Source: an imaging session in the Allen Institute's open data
# Visual cortex in apparent sleep with the eye open: a repeated picture gets through, but its echo and the response to change fade

Halfway through an hour of flashing photographs, this mouse seems to have begun drifting in and out of sleep. It stopped running, its pupil shrank to as little as a fifth of its running width, and slow waves rolled through its visual cortex. Its eye stayed open and the pictures kept coming. Then it woke and ran again.

The accident lets us watch the same 586 excitatory neurons handle the same eight pictures before, during and after probable sleep. Cells that answer the start or end of a picture went on doing so at full strength, as long as it was a repeat. But activity that normally outlasts a picture died early, and a new picture no longer stood out from a repeated one.

No brain-wave or muscle electrodes were used. Sleep is inferred from the eye, the wheel and the tissue, so it is called "sleep-like" throughout.

## The circuit and the experiment

Layer 2/3 of primary visual cortex receives the retinal image by way of the thalamus and layer 4, and passes it on to higher visual areas. Its excitatory neurons fire sparsely. They excite one another, are held in check by inhibitory neurons, and are sensitive to acetylcholine and noradrenaline, whose release changes with arousal.

The Allen Institute imaged a patch of this layer, about 400 by 350 micrometres and 175 micrometres deep, in a head-fixed, four-month-old male mouse. The excitatory cells made GCaMP6s, a protein that brightens when firing lets calcium in. "Activity" here means rises in that signal, after removing the glow of the neuropil, the surrounding mesh of axons and dendrites. It probably reflects bursts better than single spikes.

A picture appeared for 250 milliseconds, followed by 500 milliseconds of grey, and repeated until another replaced it. There were 352 such changes, and 173 flashes were omitted. The mouse had been trained to lick at changes and had seen these pictures in 22 earlier sessions. On this day the spout was withdrawn and there was nothing to earn. Five minutes of grey screen came before and after, and a short film was played ten times at the end.

## The cortex slips into slow waves

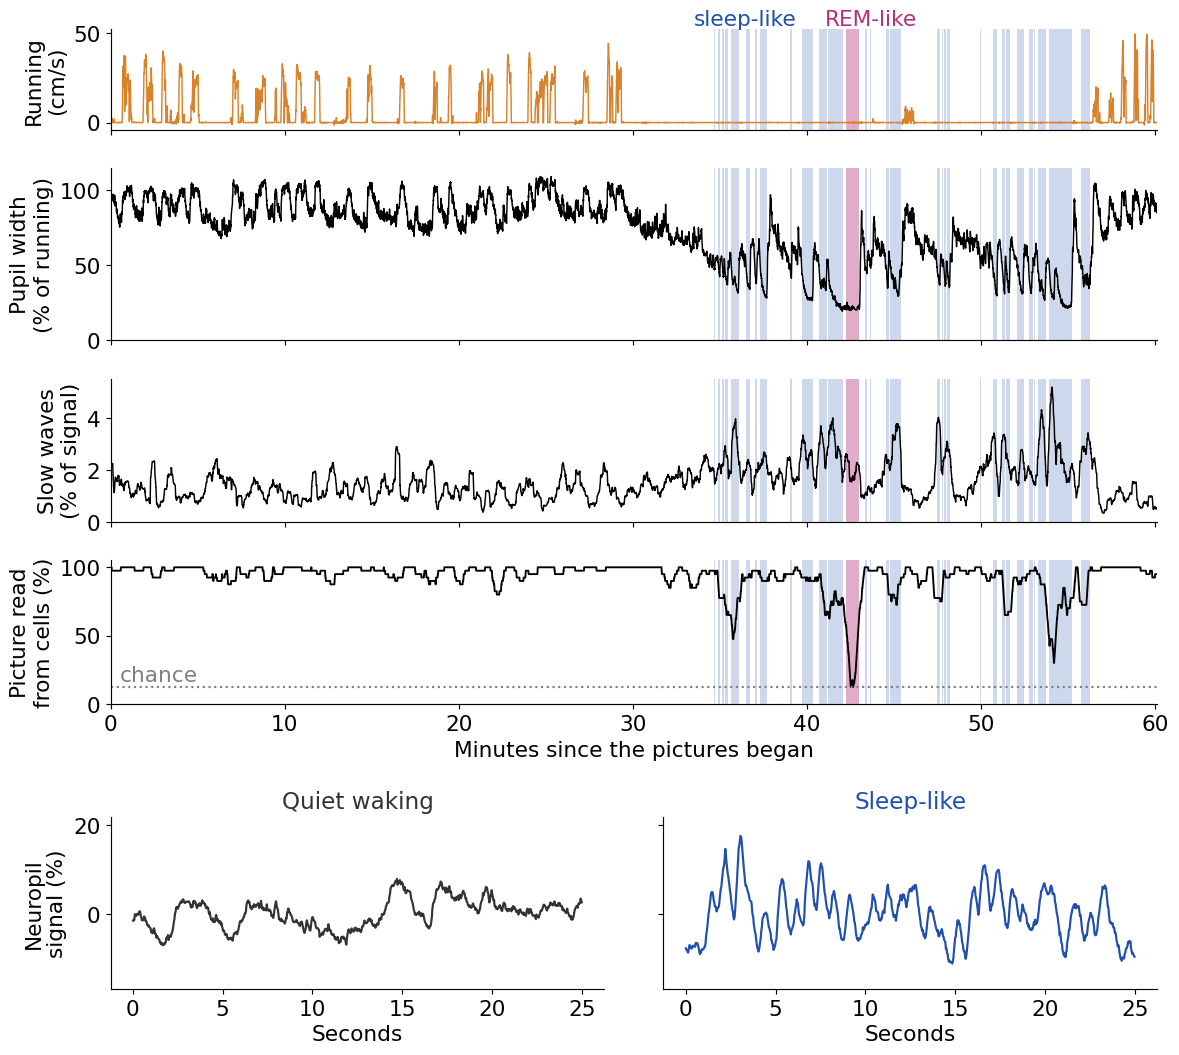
For 29 minutes the mouse alternated between running and quiet waking. It then sat almost motionless for 27 minutes. During this long rest the pupil repeatedly sank and rebounded, with 26 deep troughs typically 37 seconds apart. Still periods with the pupil below half its running width count here as sleep-like (blue in the figure). They totalled 9 minutes, in bouts that rarely lasted more than a minute. The other still periods of the rest count as drowsy (14 minutes). Median pupil width was 82% of its running value in quiet waking, 62% in drowsiness and 37% in the sleep-like state.

As the pupil closed, the neuropil brightened and dimmed more strongly, in irregular waves lasting one to three seconds. Their typical size grew from 1.3% of the signal in quiet waking to 2.9%, and within the rest they were largest when the pupil was smallest (correlation −0.53). Brain movement is an unlikely cause, since sideways movement at those frequencies fell by more than half. After the mouse woke they shrank to 0.8%.

Other work shows that head-fixed mice often fall asleep during imaging and keep their eyes open when they do (Turner and colleagues, eLife, 2020). In non-REM sleep, cortical networks alternate between active and silent phases. That alternation is the probable source of these waves, although changes in blood volume could contribute.

## The picture still gets through

In waking, 432 of the 586 cells (74%) distinguished among the pictures. About half of those answered only one picture with more than half their best response. Only about 4% of cells were detectably active in any one flash cycle of quiet waking, yet that was enough to identify the picture.

A simple readout of the population, trained on waking activity and tested on trials it had not seen, named the picture on all but one of 669 flashes during running. It was right on 96% of flashes in quiet waking and 95% in drowsiness. In the sleep-like state it was still right on **76%** (95% confidence interval 67–83%), where guessing gives 12.5%. This was with narrowed eyelids and a pupil that admitted about a fifth as much light as in quiet waking. Once the mouse woke, a readout trained only before the rest scored 99%, so the decline was not a recording going bad.

The code did shift somewhat. A typical selective cell's preferences in the sleep-like state correlated 0.44 with its waking preferences, against 0.70 for an equally large sample of quiet waking. A readout trained within the sleep-like state reached 85%. Part of the apparent loss was therefore information in an altered form.

The pathway from retina through thalamus to layer 2/3 evidently stayed open. Hearing behaves similarly: in mouse auditory cortex, slow-wave sleep dampens responses but preserves the structure of sound representations (Muller and colleagues, Advanced Science, 2025).

## Gap cells hold the picture after it has gone

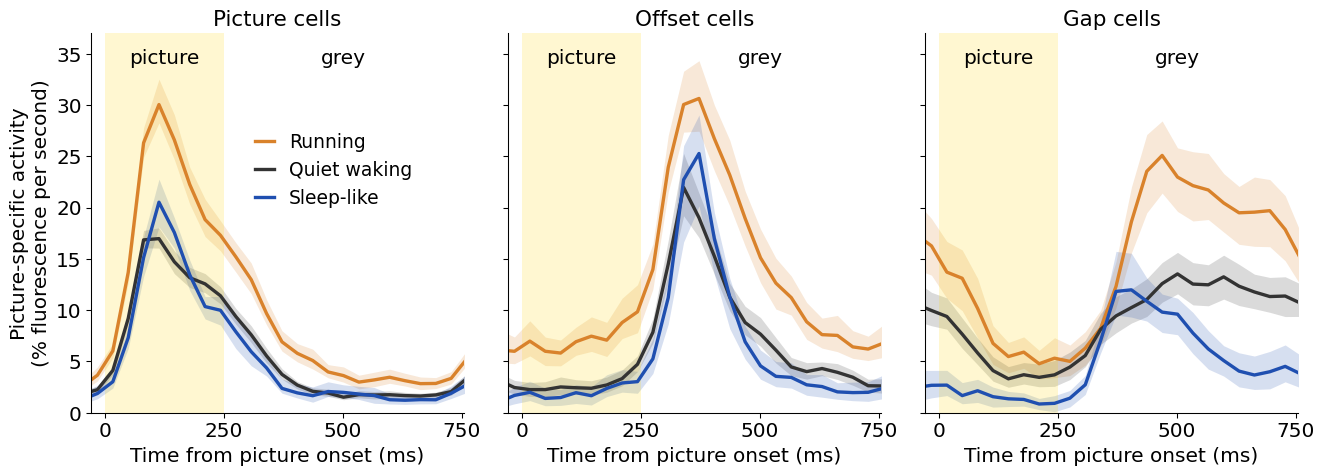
The waking population was almost as active during the grey gaps as during the pictures, because different cells took turns. Among 287 selective cells with consistent timing, 148 "picture cells" peaked while their preferred picture was on the screen. Another 68 "offset cells" peaked within 200 milliseconds of its disappearance. The remaining 71 "gap cells" peaked later still, and as a group stayed active until the next flash. These names divide a continuum, but a cell's timing tended to be its own. About two-thirds of all clearly selective cells peaked within 100 milliseconds of the same moment in two separate halves of the trials.

The figure shows each group's extra activity for repeats of its preferred picture, on trials not used to sort the cells. Gap cells were picture-specific even though the screen was the same grey every time. Their activity was not the slow fading of the indicator, because their fluorescence kept climbing during the gap. From the last quarter-second of grey alone, the population revealed the preceding picture on 69% of flashes in quiet waking and 88% in running. Running raised all three groups' responses, by factors of about 1.5 to 2.

The next flash suppressed the gap cells, even though it was their preferred picture. When that flash was omitted they carried on, at 2.7 times the level they showed when it appeared. They then faded, to about 30% of their usual gap activity a little over a second after the last picture ended.

This persistence can pass for a response to omission. Across the field, 36 cells (6%) were more active just after an omitted flash than after a real one, and 21 of them were gap cells. The population as a whole gave no omission burst. Its activity was 94% of that in a normal cycle, and it showed no burst when the hour of pictures ended either. For those 21 cells, a missing suppression is explanation enough, without any signal of surprise.

Delayed, orientation-selective activity lasting up to two seconds after a flash is known in mouse visual cortex (Funayama and colleagues, PLoS Biology, 2015). One plausible mechanism is that a picture inhibits particular cells, which rebound when it ends and are then sustained by local excitation. An afterimage inherited from the retina would look much the same.

## The sleep-like state cuts the echo short

The three groups fared differently in the sleep-like state, as the blue curves above show. For repeated pictures, picture cells kept **98%** of their quiet-waking response (interval 89–108%). Offset cells kept 107% (81–127%). Gap cells began normally and then gave out. They kept 49% of their activity over the last 300 milliseconds of the gap (37–66%), and only **35%** over its last 160 milliseconds. The loss was widespread, affecting 57 of the 71 cells.

The information in the late gap fell with them, though it stayed well above chance. The waking readout dropped from 69% to 41%, and retraining it within the sleep-like state did not help. In drowsiness it was still 69%. The loss thus came with the deepest pupil constrictions and the largest slow waves, not with sitting still.

A dimmer retinal image might leave a shorter afterimage, but pupil size alone did not set the loss. With the pupil at about 40% of its running width, gap cells kept 73% of their late activity if it was widening, a sign of arousal, and only 24% if it was narrowing.

One hypothesis is that the brief responses to the start and end of a picture are driven by incoming signals, whereas the plateau needs a cortex that can stay depolarised. With less acetylcholine and noradrenaline, a burst of activity tends to be followed by silence. Human recordings offer a parallel: sleep largely spares early responses to sound and weakens later ones, chiefly in higher auditory areas (Hayat and colleagues, Nature Neuroscience, 2022).

## A changed picture stops standing out

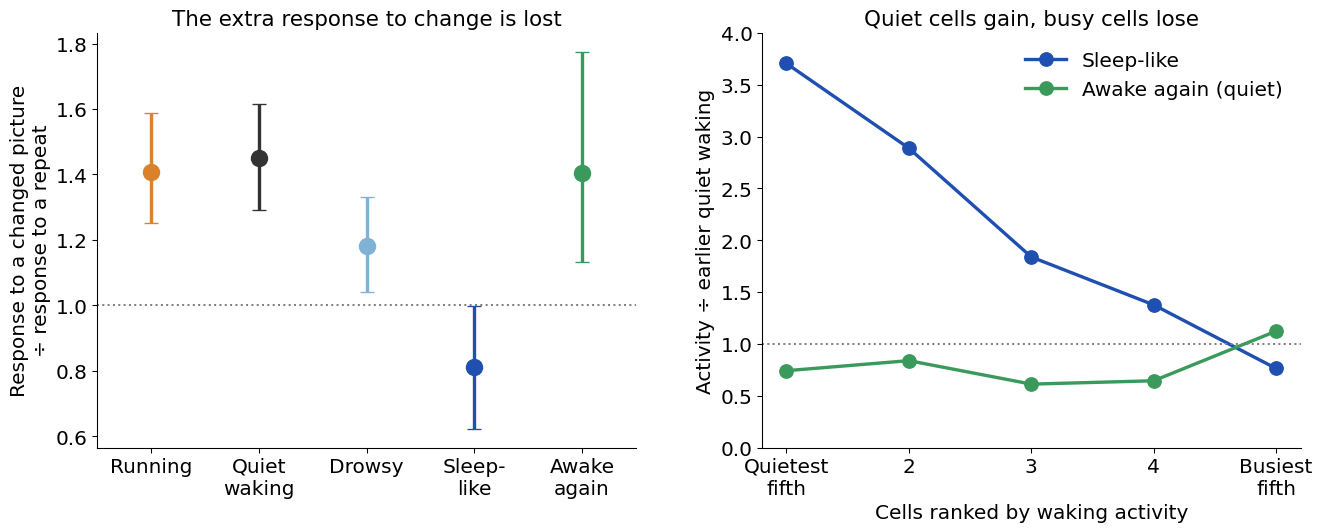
Awake, the population answered a newly changed picture more strongly than the same picture after several repeats (left panel). While the picture was on the screen, the ratio was 1.41 in running and 1.45 in quiet waking, although no reward was at stake. The boost came from picture cells, which also responded about a quarter more strongly after an omitted flash in quiet waking. That points to adaptation: repetition weakens a pathway, and either a pause or a switch to fresh inputs restores the response. Offset and gap cells did the opposite in quiet waking. The gap cells' signal after a first flash was only about half its later size, and over a whole flash cycle the population's boost nearly cancelled out.

The ratio fell to 1.18 in drowsiness and to **0.81** in the sleep-like state (51 changes, interval 0.62–1.00). It returned to 1.41 after waking (21 changes), so an hour of habituation does not explain it. The boost was clearly gone. Whether it truly reversed is uncertain, because the indicator can favour activity that builds on earlier activity.

The neuropil, which pools many more neurons, told the same story. In quiet waking it brightened by 2.2% for a change and only 0.3% for a repeat. In the sleep-like state it brightened by 1.6% for both. In quiet periods after waking, the figures were 2.7% and 0.3%. Running also raised the response to a repeat, to 1.5%, but kept the contrast, with 4.3% for a change.

The contrast collapsed from both sides. The cells' total response to repeats grew by about 40%, while their response to changes shrank by about 20%. The loss was much larger in the cells tuned to the new picture. On its first flash, picture cells gave only **41%** of their quiet-waking response (30–53%). They had nearly caught up by the second flash, and their first response recovered fully when the mouse woke.

A weaker input that adapts less would give this pattern in picture cells, and the small pupil could supply such an input. It would less easily explain why the wider network answered repeats more strongly. One guess is that inhibition in quiet waking keeps a repeated picture from stirring that network, and that this restraint lapses in sleep.

## Quiet cells take a larger share

The sleep-like cortex was not silent. Its mean activity was about 20% higher than in quiet waking, though well below running, which doubled it. The larger change was in which cells were active (right panel above).

The half of the cells that were quietest in waking became **2.6 times** as active (roughly two to four times, depending on how small a signal is counted), and 87% of them increased. The busiest tenth fell to 0.63 times their waking level. The share of all activity produced by the top tenth of cells dropped from 54% to 36%. Running recruited the quiet cells about as strongly, but it lifted the busiest too, 1.8-fold.

Extreme cells tend to look more ordinary when measured again, but these cells were ranked on separate stretches of waking, and the pattern vanished when the mouse woke. Stray neuropil light is also an unlikely cause, because large, unmistakable calcium transients at least tripled in the quiet half. Nor were weakly responding cells simply blind. Of the 154 cells with no picture preference, 68% followed the film reliably, about the same fraction as among the selective cells.

Electrode recordings in hippocampus and frontal cortex show a similar narrowing of firing rates in non-REM sleep, together with reduced interneuron firing (Miyawaki and colleagues, Scientific Reports, 2019). Here it happened under continuing visual drive. Weaker inhibition could let marginal cells cross threshold, while recurring silent phases would limit the sustained firing of the busiest.

The extra activity did not come as local clumps or mass discharges. About 5% of cells were active in an average sleep-like flash cycle. With the shared neuropil glow removed, which also removes some true common signal, trial-to-trial correlations between cells averaged only 0.013, against 0.011 in quiet waking. They declined gently with distance in both states, from about 0.017 at 15–25 micrometres to 0.010–0.013 beyond 200. Waking preferences were intermingled too: cells within 50 micrometres shared a favourite picture 13% of the time, as did distant cells. Only pairs closer than 15 micrometres were clearly more alike, and those may share light. The slow waves thus seem to be a broad, shared input that any one cell only occasionally turns into a burst.

## Forty-six seconds that look like REM sleep

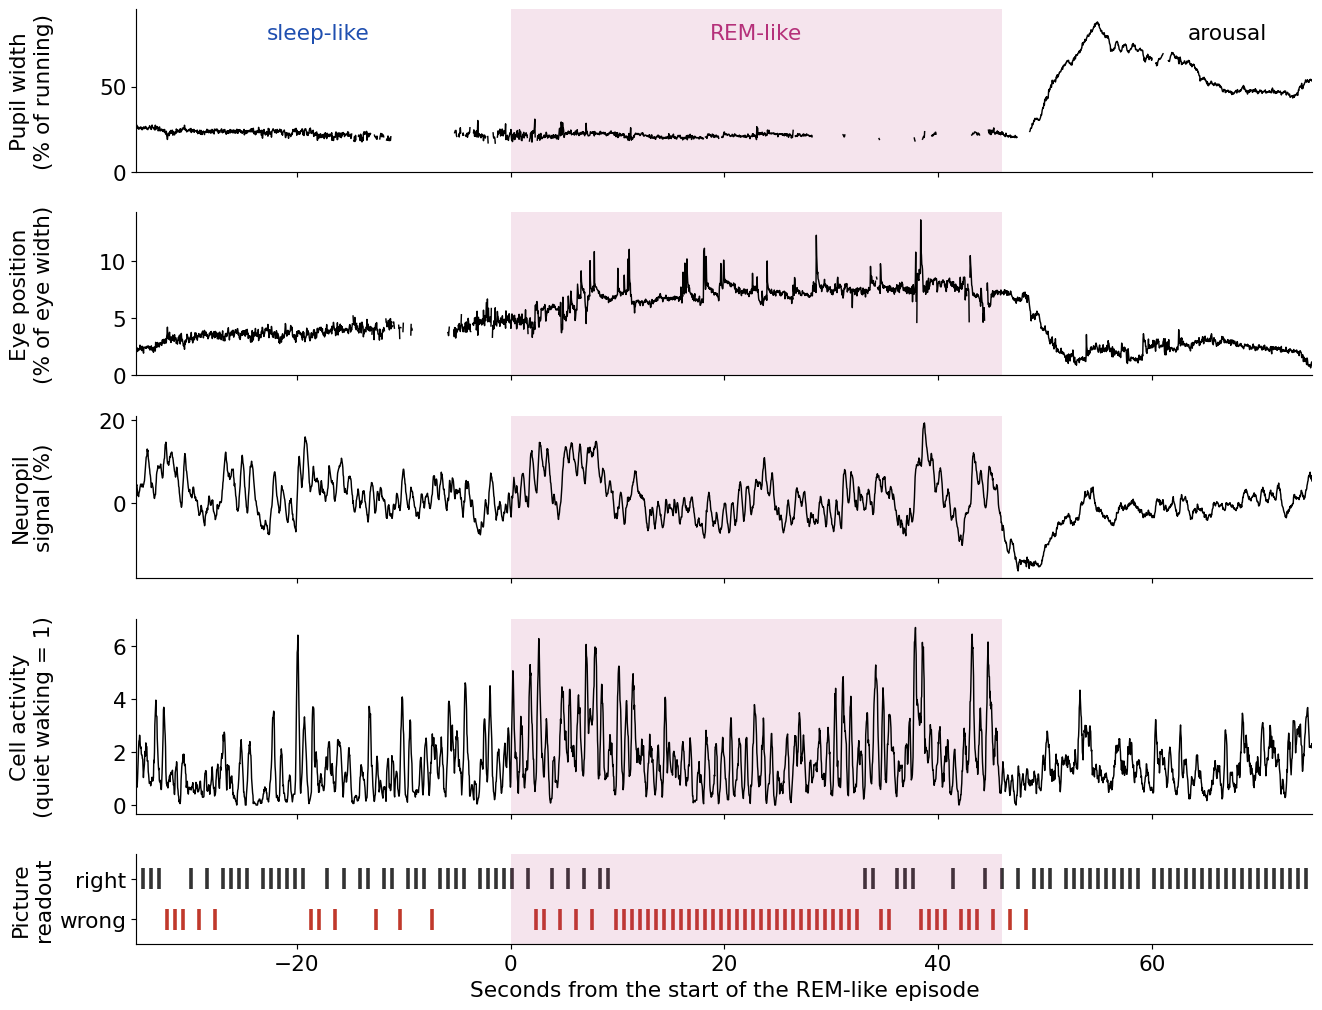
At minute 42, after a long constriction of the pupil, something different happened. The lids half closed, and the pupil, when it could be measured, stayed at about 21% of its running width. The eye slid away from its usual position by about 8% of its width and began to jerk. At least seven rapid eye movements occurred in 46 seconds, against almost none in the nine sleep-like minutes. The wheel stayed still. This combination suggests a brief episode of rapid-eye-movement (REM) sleep.

The cells became twice as active as in quiet waking, nearly matching running, and they pulsed with the screen. Activity during and just after each flash was 2.7 times that late in the gap, compared with 1.1 in quiet waking and 1.6 in the sleep-like state. Yet the waking readout named only **23%** of the 60 flashes, not reliably better than chance. The cortex followed the timing of the pictures without using its usual pattern for them.

Neither the pupil nor the lids alone account for this. Another stretch with an equally small pupil gave 68% correct, and one with equally narrow lids gave 79%. The displaced eye is the simplest explanation, since it would put a different part of each picture on each cell's receptive field. In keeping with that, flashes of the same picture still evoked somewhat similar patterns within the episode. Against it, the readout was right on 11 of the 12 flashes just beforehand, mostly of a single picture, when the eye had already moved more than halfway. The tissue also shifted about 3 micrometres sideways, so a change of focus cannot be excluded. One episode cannot separate these causes from a real change in cortical processing.

The ending was abrupt. About three seconds before the pupil opened, the neuropil began dimming to 15% below its usual level, its lowest point in the session, through a lull in activity or a change in blood volume. The pupil then widened fourfold and the eye swung back. The population identified the next 42 pictures without an error.

## What this one session suggests

In this mouse, three things that normally go together in layer 2/3 came apart. Reporting a repeated picture survived a sleep-like state. The activity that carries it through a half-second gap fell by half or more, and the strong first response to a new picture was lost. Either of those signals could help a waking mouse notice a change. It is tempting to think that sleep disconnects an animal from the world partly by shortening the memory of its sensory cortex and blunting its response to anything new, even while the input keeps arriving. Testing that would take more mice, electrical sleep scoring, and a pupil held at a fixed size.

